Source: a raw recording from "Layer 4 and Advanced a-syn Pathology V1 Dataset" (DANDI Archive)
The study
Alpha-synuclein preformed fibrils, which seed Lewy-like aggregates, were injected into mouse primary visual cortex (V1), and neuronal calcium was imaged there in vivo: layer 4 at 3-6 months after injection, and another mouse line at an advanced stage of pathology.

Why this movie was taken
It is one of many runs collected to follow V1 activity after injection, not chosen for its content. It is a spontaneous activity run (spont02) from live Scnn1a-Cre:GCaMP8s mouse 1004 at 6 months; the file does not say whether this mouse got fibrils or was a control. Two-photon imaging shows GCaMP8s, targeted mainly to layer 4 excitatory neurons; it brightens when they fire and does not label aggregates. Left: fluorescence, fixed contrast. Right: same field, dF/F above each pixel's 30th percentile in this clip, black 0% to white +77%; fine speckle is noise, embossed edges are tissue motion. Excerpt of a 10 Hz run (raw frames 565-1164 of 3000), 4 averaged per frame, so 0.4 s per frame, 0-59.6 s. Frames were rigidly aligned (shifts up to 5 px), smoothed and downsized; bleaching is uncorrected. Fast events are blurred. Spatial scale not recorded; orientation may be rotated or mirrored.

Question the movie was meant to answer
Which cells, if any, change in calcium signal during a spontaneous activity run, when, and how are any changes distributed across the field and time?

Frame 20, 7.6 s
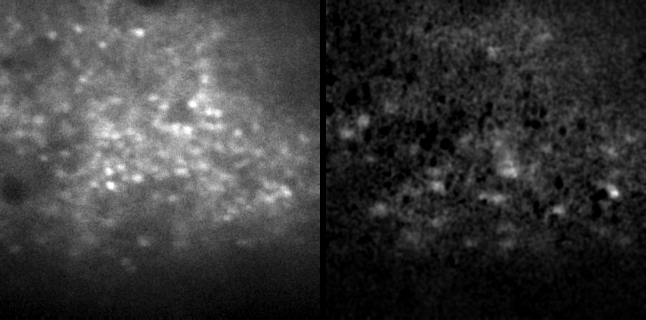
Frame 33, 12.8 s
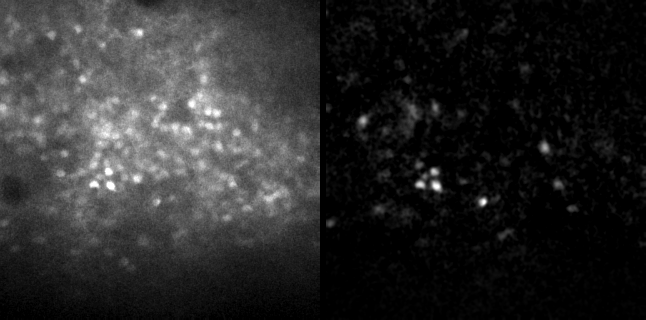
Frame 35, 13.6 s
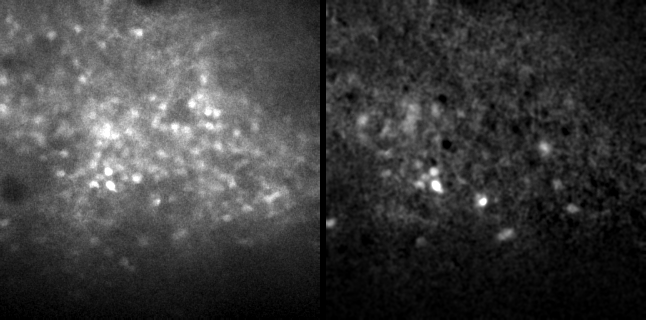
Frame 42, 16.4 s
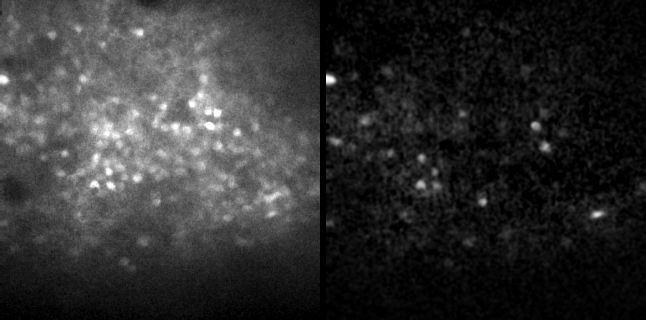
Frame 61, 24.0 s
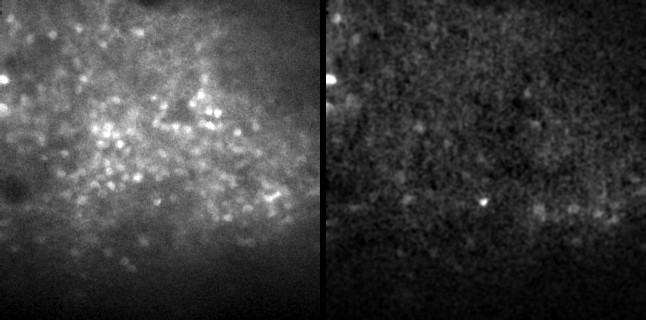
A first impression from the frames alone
Adjacent neuron sets may alternate, one dropping below its surroundings while the other is active. At 7.6 s two dark holes fall on the positions of the central pair, and the right one remains dark at 8.4-13.6 s while the local group below is very bright. Later the relation partly reverses: the group's lower cell is a dark spot at 31.2-32.0 s while the central pair is bright, and a hole lies at the group's left cell at 46.4 s while the trio is active. Lateral inhibition by unlabelled interneurons could produce such competition. The alternative is serious: bright, in-focus somata lose most light when focus shifts, and often-active cells have a raised percentile baseline. At 42.4 s group cells are dark without a strong central pair, and at 52-53 s the left central cell and the group's upper cell are active together, so exclusivity is not strict.

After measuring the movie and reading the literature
Resting-cell dark spots; no sign of local competition
The dark spots are mostly a cell at rest compared with a baseline set while it was firing; that cell did swap activity with three neighbours about twice, but it was opposed to a similar share of distant cells, so nothing here points to neighbours silencing each other.

What cannot be tested comes first: the files hold no behaviour, no interneuron signal and no axial marker, and only one minute of a five-minute run is shown. Cause is therefore open.

A bright cell near the centre (CR) is active at the start, quiet from about 3 to 18 s, then active for most of the rest. Three cells below it do roughly the reverse. CR's left partner hardly joins in, so the 'pair' is really one cell. The first reader saw dark holes where cells rested and suggested lateral inhibition.

The holes are there but say little about inhibition. Because CR is active for 64% of the clip, the display baseline (727 units) lies well above its floor (about 625); in six of seven sampled frames from 20 to 39 CR is at 613-659 while its surroundings are brighter than usual. Holes are common: 72 of 116 cells have at least three hole frames, and their number rises with baseline inflation (rho 0.46). A lower baseline cuts the mean from 5.4 to 2.1, yet 13 of CR's 21 stay, so some extra dimness is not excluded.

The trade-off is real in the traces (CR-GLo -0.83; raw -0.74) but rests on about two transitions. It is absent in frames 63-125, though some remains at the end, and CR and a group cell are high together in 17 frames.

Distance is the key test. CR opposes 4 of 10 near cells and 9 of 30 far ones, and two cells 85-98 px away oppose it as strongly as GLo. Over all pairs there is no distance effect. Removing two components of cells more than 70 px away takes CR-GLo from -0.83 to -0.36, beyond a shifted null; one component from raw traces does not, and about -0.3 stays. This favours a shared field-wide pattern without excluding a small local part.

Chance remains serious: near anticorrelated pairs are not clearly above a shift null before global regression (3/114 raw, 5/114 subtracted). My earlier claim that other movies repeat the pattern is withdrawn: without regression, near pairs exceed the null in 0 of 4 and far pairs only marginally in 2 of 4. Tissue texture also changes at about 16 s, and regressing it weakens the relation, although most bright cells hold steady and CR is bright in a poor-match frame.

Opposite-signed V1 ensembles are known (PMC11015011), as are locomotion-opposed cells (PMC8376248). No source paper was found. What is left is one unreplicated slow example.

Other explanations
Independent slow bouts coinciding by chance (about 25%). For: two switches, autocorrelation 4-8 s; near anticorrelated pairs are not above null before regression (raw 3/114, p 0.105; neuropil-subtracted 5/114, p 0.08), and raw far pairs are not either (6/706, p 0.73). The earlier p=0.002 for the most negative near pair shifted already-regressed traces. Against: far pairs after neuropil subtraction 42/706, null 17.9, p<0.0025; far components absorb much of CR-GLo.
Axial focus or tissue shift as main cause of switching (about 15%). For: poorer texture match in the first 16 s; texture components correlate with CR -0.64, -0.58; regressing texture, focus and global terms leaves 0.13/-0.41/-0.24. These regressors may contain activity. Against: CR is clipped-bright at frame 2, a poor-match frame; in 29 bright cells the 4-17 s/25-44 s ratio spans 0.89-1.09 (10-90%), CR 0.73, GU 1.37, GLo 1.42; CR is not darker in poor-match frames inside 4-17 s (642 against 635).
Local lateral inhibition (about 8%). For: three group cells of CR's 10 near active cells oppose it, a fourth does too; a residual near -0.3 survives far-cell components; joint low 1 frame only. Against: same share among distant cells (9-10 of 30), the other near cells mostly positive (5 of 6 unnamed ones; CL 0.74), no anticorrelation in frames 63-125. Not excluded; needs interneuron imaging or silencing.

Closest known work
PMC11015011 (opened, passages), the nearest: awake mouse visual cortex; each ensemble has activated and inactivated neurons with heterogeneous spatial distribution. Same: opposite-signed sets in one field. Differs: ensemble events during visual stimulation, sub-second to 2 s. Left as new: only one example of 10-40 s spontaneous opposite plateaus in a layer 4-targeted line.
PMC8376248 (opened, passages): spontaneous V1 layer 2/3 activity, neurons positively and negatively correlated with locomotion. Same: opposite-signed cells. Differs: layer 2/3, locomotion measured, no neighbour test in passages read.
PMC5823956 FISSA (opened, passages): neuropil in soma ROIs, negative transients after subtraction, 5th-percentile f0. Same: processing can give false negative soma signals. Differs: subtraction, not a raised percentile baseline.
PMC10774145 (opened, passages): stimulated V1 ensembles suppress cells beyond 30 um, can activate closer similarly tuned ones. Same: suppression between excitatory sets is possible. Differs: causal; scale unknown here.
PMC8643497 (opened, passages): fibril-seeded mice, S1 layer 2/3, raised spontaneous activity and whisking-associated synchrony. Differs: no alternation in passages read.
PMC8853659 (opened): human MEG arousal; not comparable.
PMC7604497 (abstract only): theory of feature-specific suppression.

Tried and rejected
Could processing produce it? Holes: yes, largely. The 30th percentile is taken inside a 60 s excerpt of a 300 s run in which CR happens to be mostly active, and negative values are shown as black. Four-frame averaging, smoothing and clipping cannot create 10-40 s plateaus, but clipping hides their shape. Single-plane imaging with rigid alignment does not correct axial shifts. Switching: not created by the display, since raw traces show it (CR-GLo -0.74), but neuropil subtraction raises negative pair counts (raw near 3 and far 6, subtracted 5 and 42) and global regression raises them further (15 and 108).
Withdrawn from my first draft: 'four of five other movies repeat it' and the pair shares 13% against 15%, both from globally regressed traces compared with a null shifted after regression. In a check near pairs were even commoner than far ones in 16238760 (3/52 against 14/543) and 16239006 (1/26 against 9/409).
Other checks: static-texture correlation 0.938 between epochs, 0.945 and 0.951 within. CR falls below 95% of its p8 only at frames 16, 19, 24, 25; frame 16 is the worst texture frame. Frames 21-150 give -0.63/-0.80/-0.67 (this includes regained CR activity after the second switch); frames 56-150 give -0.07/-0.31/0.21. Silence and active suppression cannot be separated here. Searches: checks.

